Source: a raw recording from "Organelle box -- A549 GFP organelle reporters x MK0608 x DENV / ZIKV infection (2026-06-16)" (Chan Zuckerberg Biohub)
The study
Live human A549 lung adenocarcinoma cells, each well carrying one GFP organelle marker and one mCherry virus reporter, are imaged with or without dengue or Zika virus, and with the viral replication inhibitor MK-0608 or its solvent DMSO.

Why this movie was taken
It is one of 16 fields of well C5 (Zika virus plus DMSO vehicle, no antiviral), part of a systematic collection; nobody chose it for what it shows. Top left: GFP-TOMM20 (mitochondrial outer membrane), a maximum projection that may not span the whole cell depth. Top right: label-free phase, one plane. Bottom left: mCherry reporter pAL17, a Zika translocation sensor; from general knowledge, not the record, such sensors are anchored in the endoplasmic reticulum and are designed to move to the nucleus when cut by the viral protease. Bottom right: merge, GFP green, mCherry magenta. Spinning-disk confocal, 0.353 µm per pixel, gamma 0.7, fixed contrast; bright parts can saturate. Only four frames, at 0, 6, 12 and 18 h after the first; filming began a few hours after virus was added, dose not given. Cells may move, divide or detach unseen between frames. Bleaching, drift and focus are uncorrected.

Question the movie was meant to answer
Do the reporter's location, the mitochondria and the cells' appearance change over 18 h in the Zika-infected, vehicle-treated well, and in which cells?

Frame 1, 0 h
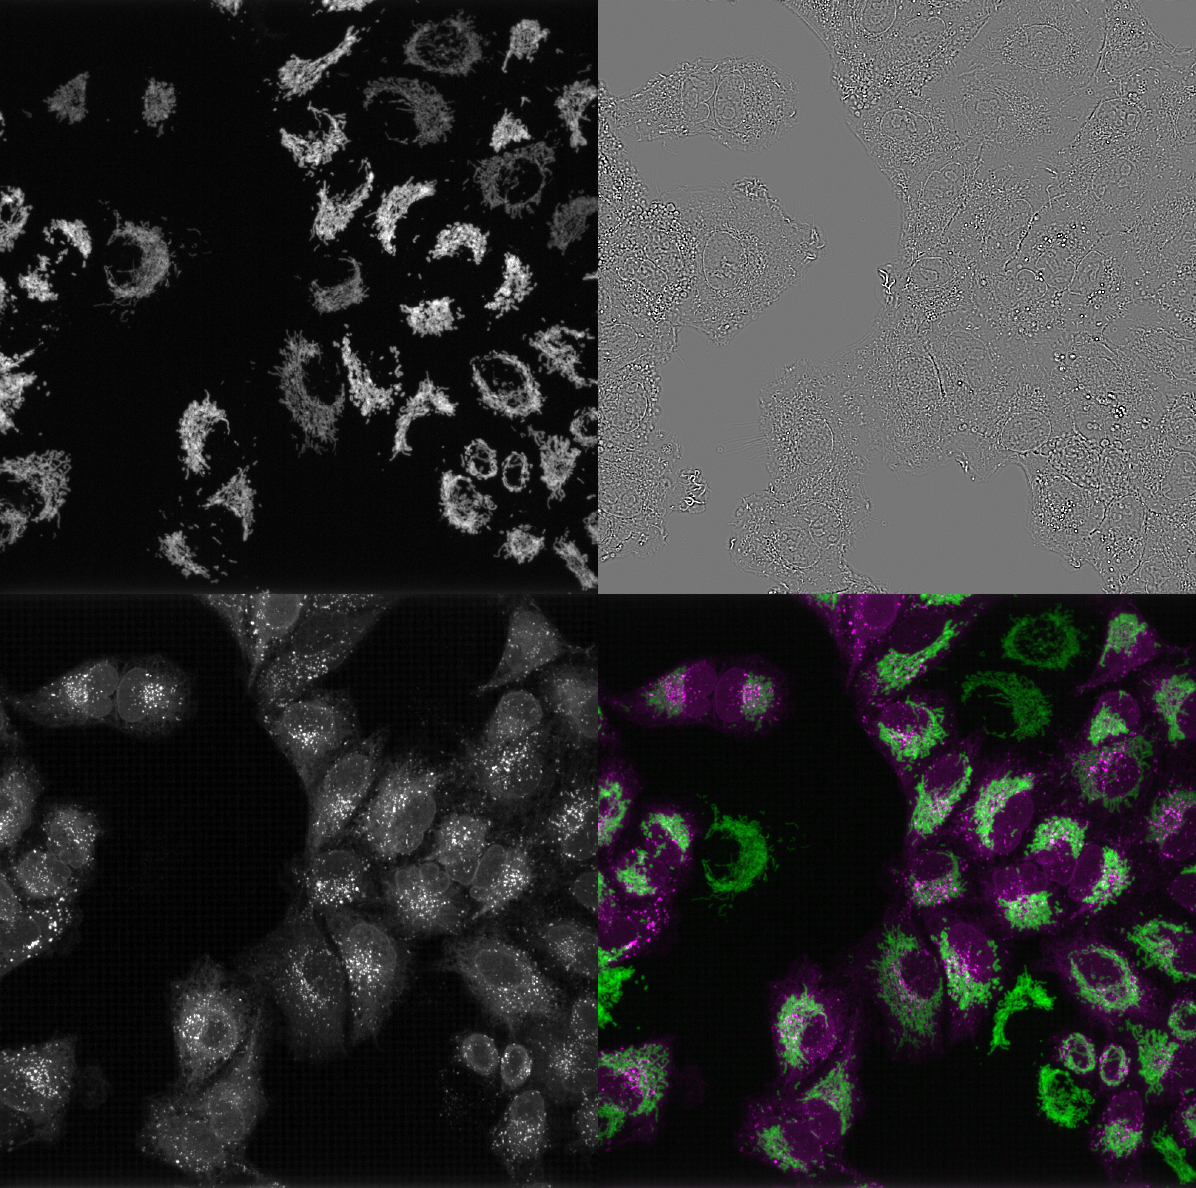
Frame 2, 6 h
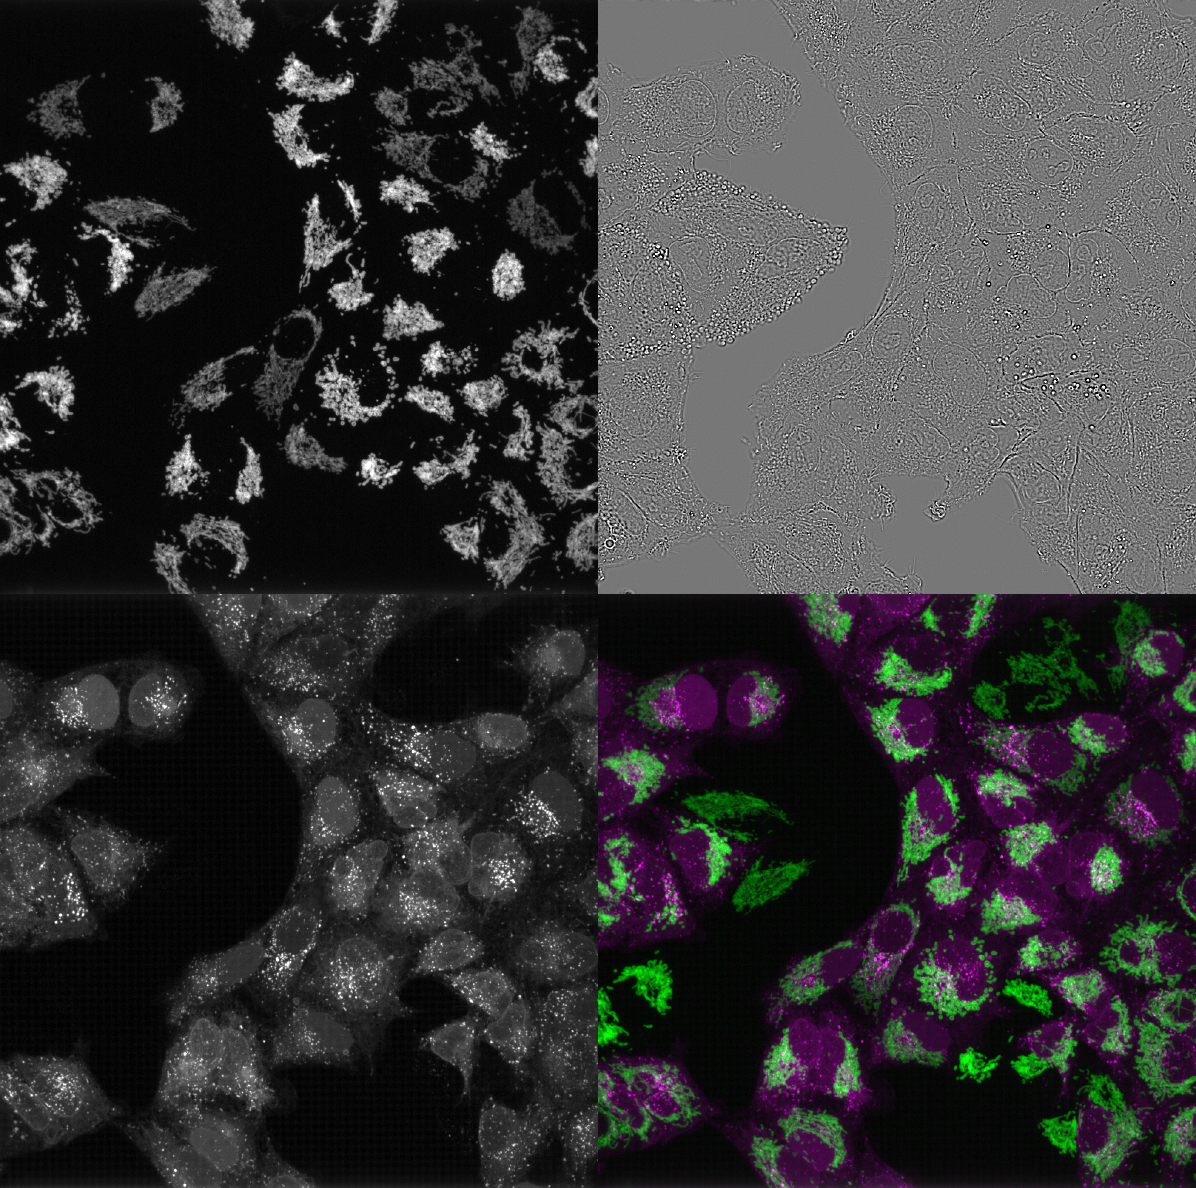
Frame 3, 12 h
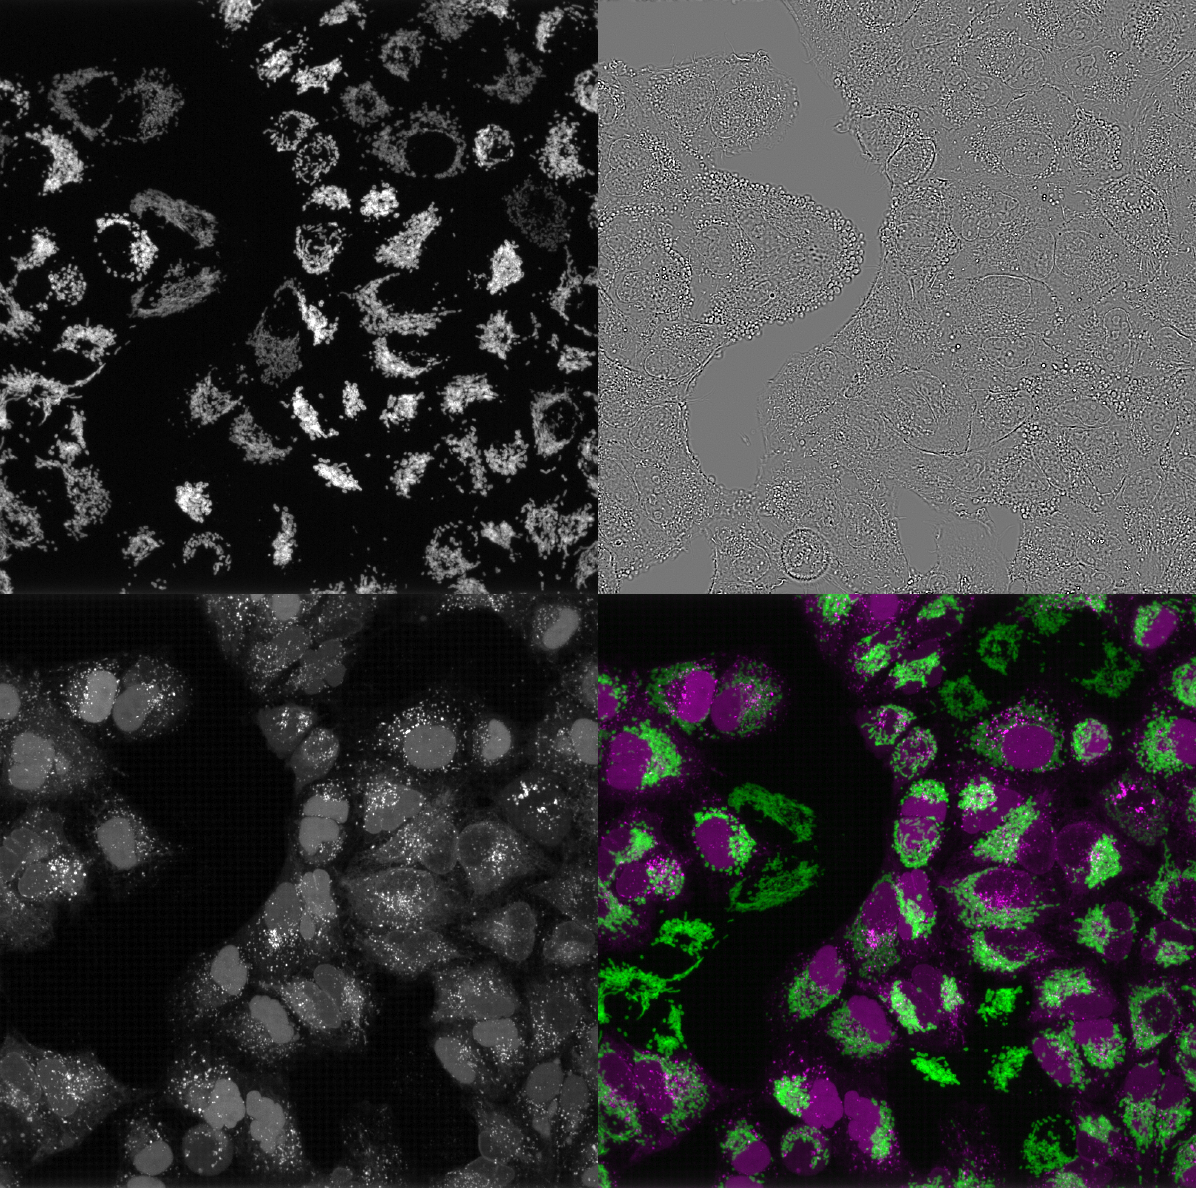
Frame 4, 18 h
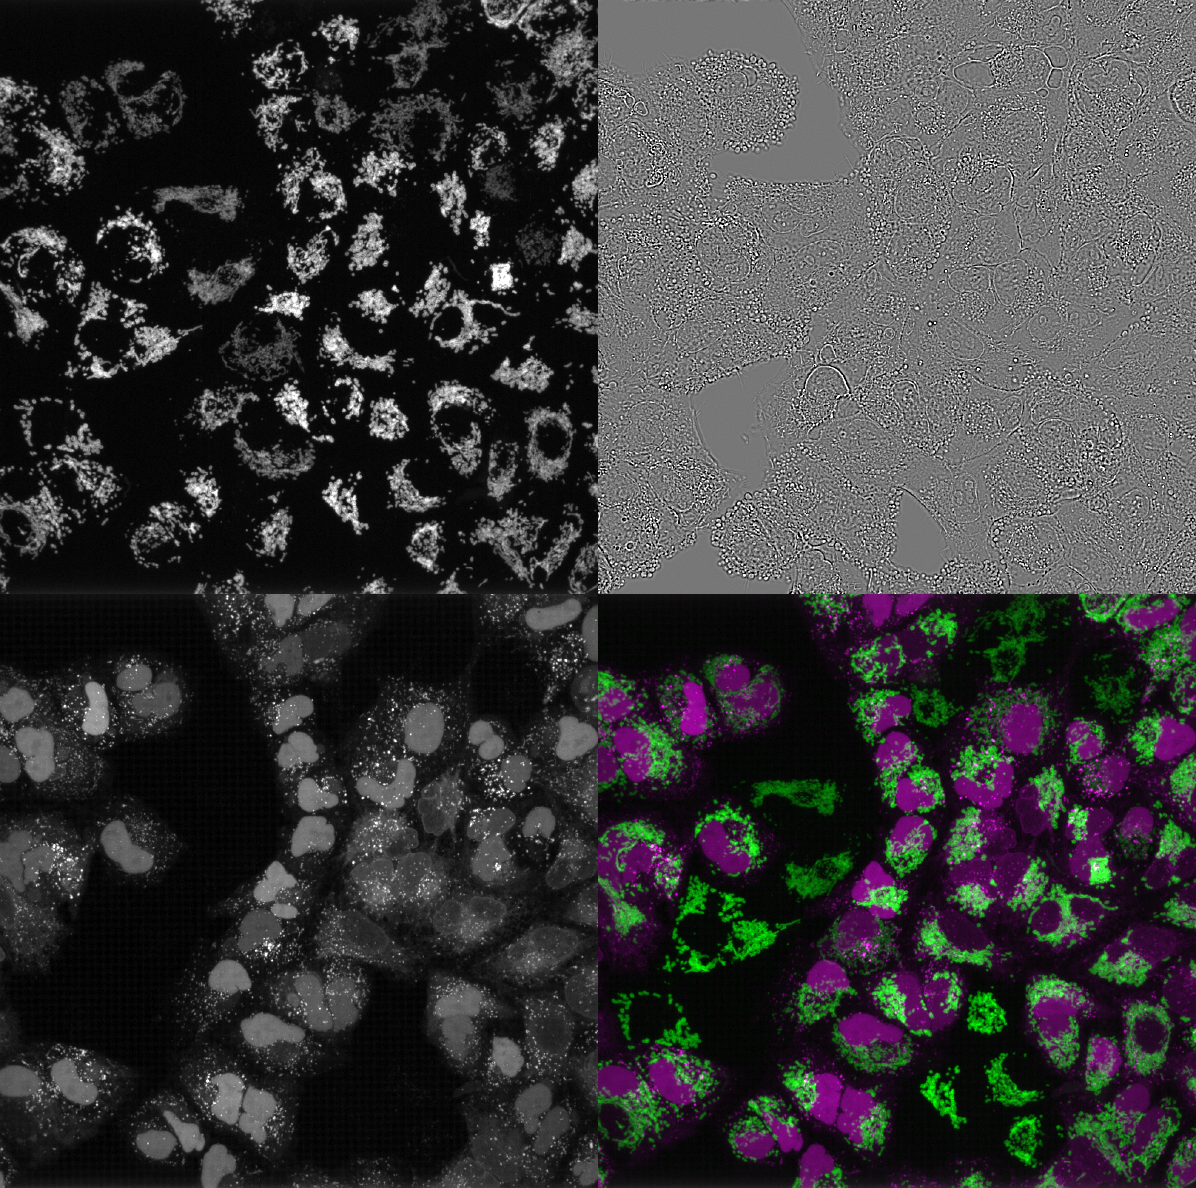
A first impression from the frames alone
The Zika sensor moves into nuclei cell by cell over 6 to 18 h, leaving some neighbours unconverted. Frames: a few nuclei brighten by 6 h, many by 12 h and more by 18 h, while cytoplasm dims in the cells followed. Notes: strongly filled nuclei go from about 0.3 to 7% of the field, against under 1% in uninfected fields and about 1% with MK-0608. Established: pAL17-type sensors are cut by the viral protease. Inference: onset of viral polyprotein processing differs by many hours between neighbours, through unequal virus entry, secondary spread or different antiviral states. Each condition is a single well, and MK-0608 fields still hold some filled nuclei.

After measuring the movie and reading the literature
Zika protease sensor enters nuclei, cell by cell
In one Zika-infected well, a red sensor meant to be cut by the viral protease moved into the nucleus of many but not all lung cells over 18 hours (41 of 54 hand-marked sensor-carrying nuclei in this field), which two uninfected fields hardly show; this is the sensor's expected and already published behaviour.

What cannot be tested comes first: there is no viral antigen stain, no uncleavable sensor and no replicate well, so cleavage and per-cell infection are inferred.

The first reader's observation holds. At the start the mCherry sensor lies in a reticular cytoplasm, the nuclear rim and puncta, with nuclei darker than cytoplasm. Over 18 h filled nuclei appear: objects over twice their surrounding ring number 1, 8, 23, 36 at 0, 6, 12, 18 h. In 8 of 8 converting cells followed to the end the nuclear/cytoplasmic ratio reaches 3.7-7.4, and in 9 of 9 followed cells nuclear signal ends higher and cytoplasmic lower, so the sensor is redistributed. These cells were chosen because they convert.

Timing differs: one cell reaches 5.4 by 12 h; another, apparently dividing then, is still at 0.9 and passes 7 by 18 h. At 18 h 41 of 54 hand-marked sensor-positive nuclei exceed 1.6, while 12 clearly hold cytoplasmic sensor. Sites picked without looking at mCherry show the same rise (0/30 to 15/51, uninfected 1/109 and 0/99) but a much lower share, since they include gaps between cells and miss filled nuclei. The converted fraction is therefore uncertain; the change is not. Projection would blur the ratio, not create an infection-dependent rise.

The change follows infection: a second field of the well gives 1, 2, 28, 35, while the two uninfected fields never exceed 2. In both MK-0608 fields conversion is lower and later, but present: 18 and 24 objects at 18 h. The reader's 'about 1%' of area is reproduced but understates this, because those nuclei are dimmer.

The best explanation is the intended one, release of the anchored sensor by the viral protease, established for a similar reporter in the same cell line with protease-dead and uncleavable controls. Passive leakage is unlikely at ratios of 4-7. The reader's causes of unequal timing (entry, spread, antiviral state) remain untested. Conversion was stronger near the gap in this field, but not in three others, and similarity between neighbours is confounded by sister cells.

No paper accompanies the record, which only names a translocation sensor. The finding is known: in A549 cells translocation starts at 8-9.5 h in individual cells and the converted fraction rises to about 28 h, with unconverted neighbours followed. Dengue work reports single-cell half-times averaging 14 h. Partial Zika inhibition by this drug near 20 uM is also reported. What remains is a sound positive control, useful for sorting cells when reading the mitochondria.

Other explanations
1. Non-specific entry of mCherry through virus-induced nuclear-pore damage or mitosis (about 5%): for, flavivirus proteases are reported to damage nucleoporins (PMC7354628, abstract only), and T4 and T5 appeared to divide. Against, N/C of 4-7 means accumulation, not equilibration; uninfected fields contain dividing cells and do not convert. Free mCherry binding in nuclei is not excluded.
2. Medium, time or phototoxicity (about 1%): uninfected fields imaged the same way stay flat, but they are other wells.
3. Unconverted cells lack sensor: true of GFP-only cells; not of the 12 hand-marked cells with cytoplasmic sensor and N/C 0.5-1.2.
4. Projection or focus: the caption says GFP is a maximum projection and does not say how mCherry was reduced. Projection can add cytoplasm over nuclei, blurring N/C and lowering high ratios; a focus shift could alter puncta or the rim. Neither would fill nuclei in infected wells only.
5. Gap edge sets timing: main field only (Spearman -0.43, p=0.001); no such peak in C5_8, D5_14 or D5_12.
6. Local spread or shared lineage: neighbours resemble each other in one field (r=0.42, p=0.007), equally explained by sister nuclei and the edge gradient. Cannot tell.

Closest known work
Nearest: PMC5850402 (opened). A549 cells with ZIKV-NLS-GFP, live imaging every 10 min. Nuclear GFP first seen in individual cells from 8-9.5 h, fraction of nuclear cells rises to 28 h then plateaus, mock does not convert, unconverted cells in infected cultures are followed; protease-dead and uncleavable controls done. Same: cell line, virus, kind of readout, gradual rise with unconverted cells. Differs: GFP sensor, no MK-0608 arm, no TOMM20 label. Left as new: only this dataset's numbers.
PMC9640912 (opened): ER-anchored NLS reporter in U2OS with dengue, translocation from about 8 h, average half-maximum about 14 h, single-cell half-times. Differs: virus and cell line.
PMC4862633 (passages opened): 7-deaza-2'-C-methyladenosine (MK-0608's compound, established knowledge) inhibits ZIKV RNA replication dose-dependently, with partial effect at 22 uM in Vero cells. Consistent with incomplete block at 30 uM; no sensor imaging.
PMC7354628 (not opened, abstract only): nucleoporin damage in DENV/ZIKV infection; relevant to the leak rival.

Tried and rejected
Edge-of-gap effect: significant in the main field, not repeated in three others. Local-spread test: neighbour correlation positive but confounded by sisters and the edge. A fixed brightness threshold was replaced by a local ratio because it misses dim converted nuclei in drug-treated wells. The ratio detector misses some curved nuclei, and its weak hits (1.6-2) include puncta-rich cytoplasm, so counts are approximate. Nucleus picking blind to mCherry confirmed the direction but gave 29% instead of 76% converted in the main field; I do not rely on either as a true fraction. Literature searches on nuclear shape and drug delay gave nothing closer; bent nuclei in converted cells were seen but not tested.

